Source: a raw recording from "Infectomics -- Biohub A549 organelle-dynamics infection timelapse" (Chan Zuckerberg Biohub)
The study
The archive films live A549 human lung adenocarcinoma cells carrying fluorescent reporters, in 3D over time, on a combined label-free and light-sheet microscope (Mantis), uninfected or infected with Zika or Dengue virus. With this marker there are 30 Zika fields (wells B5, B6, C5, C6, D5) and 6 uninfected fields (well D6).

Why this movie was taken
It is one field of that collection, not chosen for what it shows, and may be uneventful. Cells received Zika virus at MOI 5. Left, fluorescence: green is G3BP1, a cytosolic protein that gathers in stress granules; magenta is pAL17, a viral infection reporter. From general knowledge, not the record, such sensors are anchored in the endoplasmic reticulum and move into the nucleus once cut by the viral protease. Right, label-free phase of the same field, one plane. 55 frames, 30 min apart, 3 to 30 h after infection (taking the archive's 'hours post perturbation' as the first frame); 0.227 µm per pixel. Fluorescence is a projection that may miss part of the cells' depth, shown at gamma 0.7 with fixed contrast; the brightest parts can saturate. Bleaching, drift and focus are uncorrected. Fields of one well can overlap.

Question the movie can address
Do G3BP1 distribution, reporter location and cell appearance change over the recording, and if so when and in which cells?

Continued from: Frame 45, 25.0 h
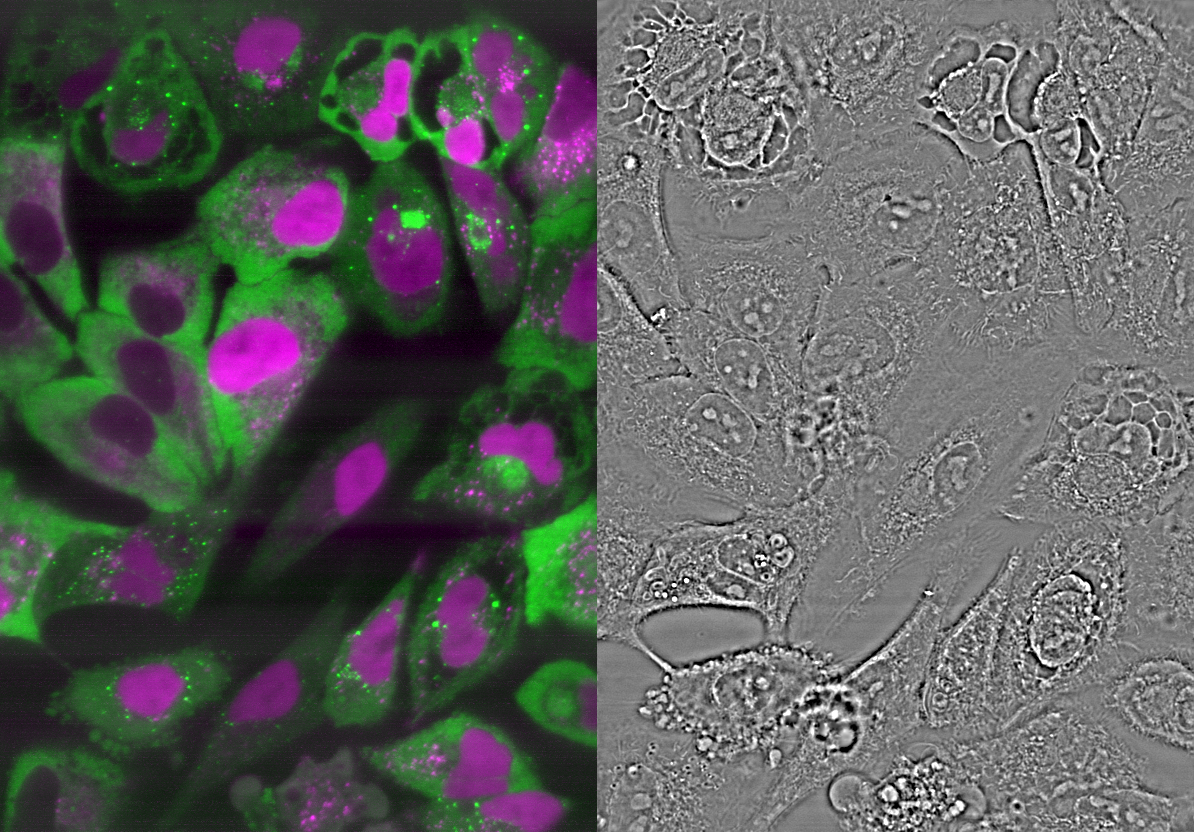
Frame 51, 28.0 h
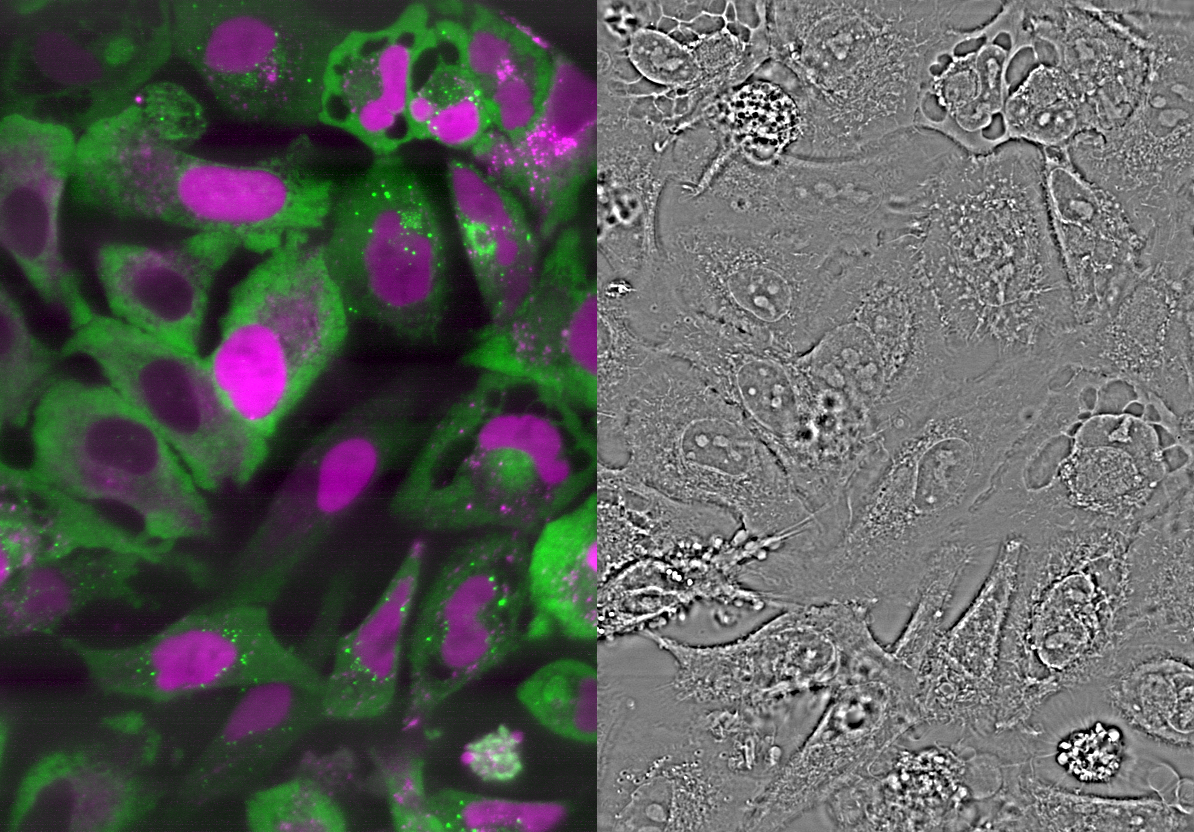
Death now reaches a vacuole-filled cell, but vacuolation and blebbing do not lead to one fixed outcome. The lower of the upper-left vesicle-bearing cells contracts by 25.5 h, fragments its G3BP1-containing cytoplasm by 26.0 h, then persists as a compact, granular body. At lower right, a granule-bearing cell with high nuclear pAL17 had collapsed into blebs by 25.5 h, and its remnant retains G3BP1. Virus-linked death is plausible in both, but unproven. The left granule-bearing cytoplasm retracts into refractile blebs and fibres by 28.0 h, perhaps beginning the same course.

The triangular lower-left cell instead loses its blebs and re-spreads by 26.5 h, which favours a reversible cortical contraction or recovery from early apoptosis. The right-edge cell's vacuoles become fewer as G3BP1 fills more cytoplasm, suggesting fusion or partial collapse. Beside the central pair, the G3BP1 body loosens, regroups and loosens into puncta, favouring a reversible cluster over lasting coalescence. In the adjacent upper-right cell G3BP1 instead settles into a ring beside the nucleus.

The upper central-pair cell advances into vacated space with smooth G3BP1 and bright nuclear pAL17, so presumed viral protease activity has not stopped motility.

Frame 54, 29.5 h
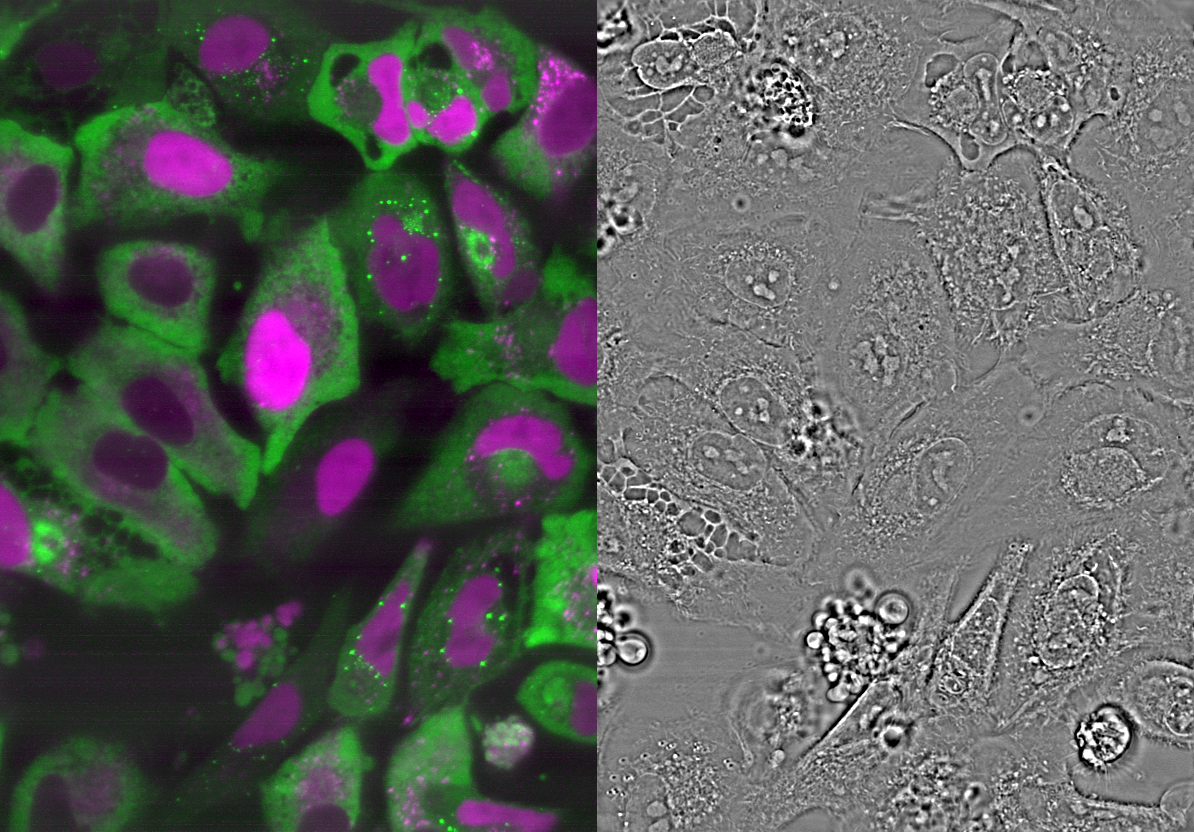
Death and vacuole turnover now diverge sharply among cells with high nuclear pAL17. The triangular lower-left cell, which survived its earlier blebbing, stays spread with granules through 29.0 h, then breaks into a cluster of blebs by 29.5 h. pAL17 remains in the fragments while G3BP1 is mostly lost, so this probably is apoptosis with early membrane leakage. Its 26.5 h recovery only delayed death, though the virus is not shown to be the trigger.

On the left, the two-nucleus cell that carried small G3BP1 puncta for many hours has apparently become the blebs at the left edge by 29.0 h. Its former neighbour, a cell with smoother G3BP1 and coarse pAL17 puncta, spreads into the vacated space. This neighbour has a bright nucleus, a growing honeycomb of vacuoles and a juxtanuclear G3BP1 body.

The right-edge cell loses its remaining large vacuoles mostly by 28.5 h, and the upper-right pair keeps fewer. Both stay attached, so vacuolation is reversible here, perhaps through fusion or emptying, rather than a committed paraptosis-like death. Left-cluster cells remain smooth with dim nuclei, showing no sign of productive infection.

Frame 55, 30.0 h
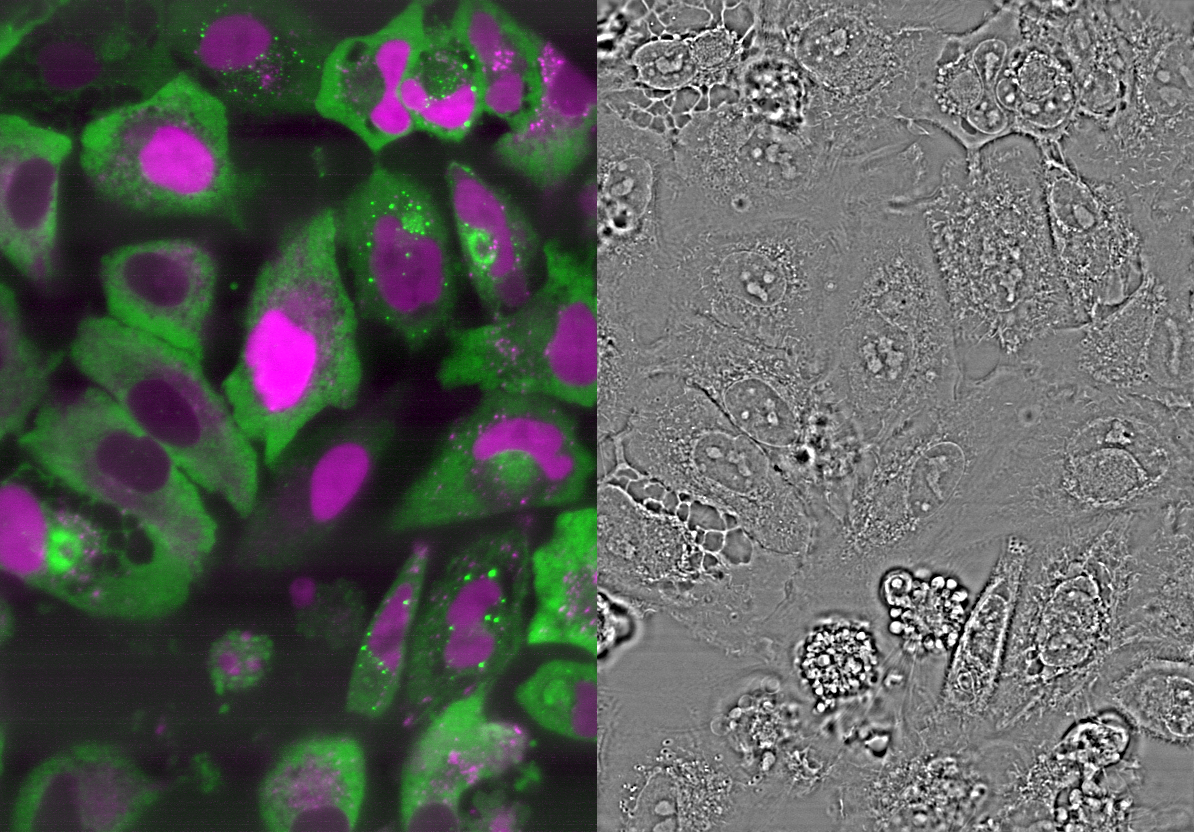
Death continues among cells with high nuclear pAL17 as the recording ends. The dim, elongated cell beside the triangular cell's remains was still spread at 29.5 h. Its nucleus is now gone from that place, and a second blebbed body lies nearby. The more G3BP1-rich body is probably its newly collapsed cytoplasm, while the paler one fits the triangular cell after further leakage, although the two could be swapped. A lower-edge cell at the right also loses its bright, flattened nucleus as blebbed material appears there, so it has probably died too.

The spindle cell and its granule-bearing neighbour keep their G3BP1 puncta, so their response has lasted many hours without killing them. In the left honeycomb cell vacuoles look fewer and larger, suggesting fusion, and its juxtanuclear G3BP1 body is now a bright ring.

The central pair remains smooth with bright nuclei, and left-cluster cells smooth with dim ones. Presumed viral protease activity thus ends in different states: no granules, persistent granules, vacuolation or death. In uninfected fields filmed the same way, nuclei stay dim and G3BP1 smooth to 30 h, which ties the nuclear shift and granules to virus exposure, but no single death here is proven viral.

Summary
A549 cells hold G3BP1 dispersed in the cytosol while they translate, and condense it with stalled mRNAs into granules under stress. Zika protease should separately free pAL17 from ER membranes to enter the nucleus. At 3.0 h most cells had smooth G3BP1 and dim nuclei; one cell's granules shrank and were gone by 5.0 to 5.5 h. Nuclear pAL17 first rose from 5.5 to 7.0 h in one left-side cell and at 7.0 h in two at lower right, then in many cells by 14.0 h, and in the central pair by about 20 to 22.5 h. Granules appeared from 9.0 h, cell by cell. They typically burst within 30 minutes, then shrank to fewer small puncta that could last for hours, with a new round near 21.5 to 22.0 h. Divisions continued from 4.5 to 18.0 h. Blebbing deaths began at 11.0 h and recurred to 30.0 h. G3BP1-free spaces opened in single cells from about 14.5 h; large vacuoles spread from about 23 h and partly reversed in some cells. A left-cluster group stayed smooth and dim-nucleated, so exposure to virus led individual cells to very different states.

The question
The movie answers yes for all three features. pAL17 becomes nuclear in many cells (7.0, 14.0 and 22.5 h), G3BP1 condenses in a subset (clearest at 12.5 and 22.5 h), and cells vacuolate or die (25.0 and 30.0 h). Where both occur, the nuclear rise usually begins before the granules, by about two hours in the spindle cell and nine in the triangular cell. The central pair, however, has bright nuclei with smooth G3BP1 at 30.0 h, and the 3.0 h granule-bearing cell had no nuclear gain, so neither signal predicts the other. Uninfected fields of another well kept dim nuclei and smooth G3BP1 to 30 h without honeycomb vacuoles, while a second infected well repeated the rise in G3BP1 puncta. Virus exposure therefore accounts well for the nuclear shift and most granules. Without viral staining, its part in any one vacuole or death stays unproven.

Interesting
1. *G3BP1 rings or compact bodies form beside nuclei, some indented (11.0, 22.5 and 30.0 h).* Zika builds a ring-shaped ER compartment beside the nucleus in other human cells (PMC13517270), but reports conflict on whether G3BP1 enters replication sites (yes in PMC6613768, no in PMC10830107). G3BP1 may equally be filling space around organelles. The structures are clear, their identity is a guess. Staining for dsRNA, NS3, a second stress-granule protein and Golgi would test this.

2. *Large granules give way to small, long-lived puncta (left two-nucleus cell from 12.5 h, cell beside the central pair from 13.0 h).* In A549 cells RNase L turns dsRNA-driven granules into small G3BP1 bodies (PMC7008361); partial recovery of translation is the alternative. The size change is clear, the cause a guess. RNase L knockout cells and a translation reporter would separate these.

3. *Neighbouring left-cluster cells stay dim-nucleated and smooth through 30.0 h.* They may have escaped infection, be protected by interferon, or cleave the reporter poorly. The pattern is clear, the cause unknown. Viral RNA FISH with interferon-response staining, and JAK inhibition, would separate these.

4. *Vacuoles shrink in cells that stay attached (25.0 to 29.5 h), and one blebbing cell re-spread at 26.5 h before dying.* Damage may stay reversible for hours. I am moderately sure of the reversals, less of the mechanism. Live ER and endolysosomal markers with caspase and membrane-permeability dyes, in infected and uninfected cells, would test this.

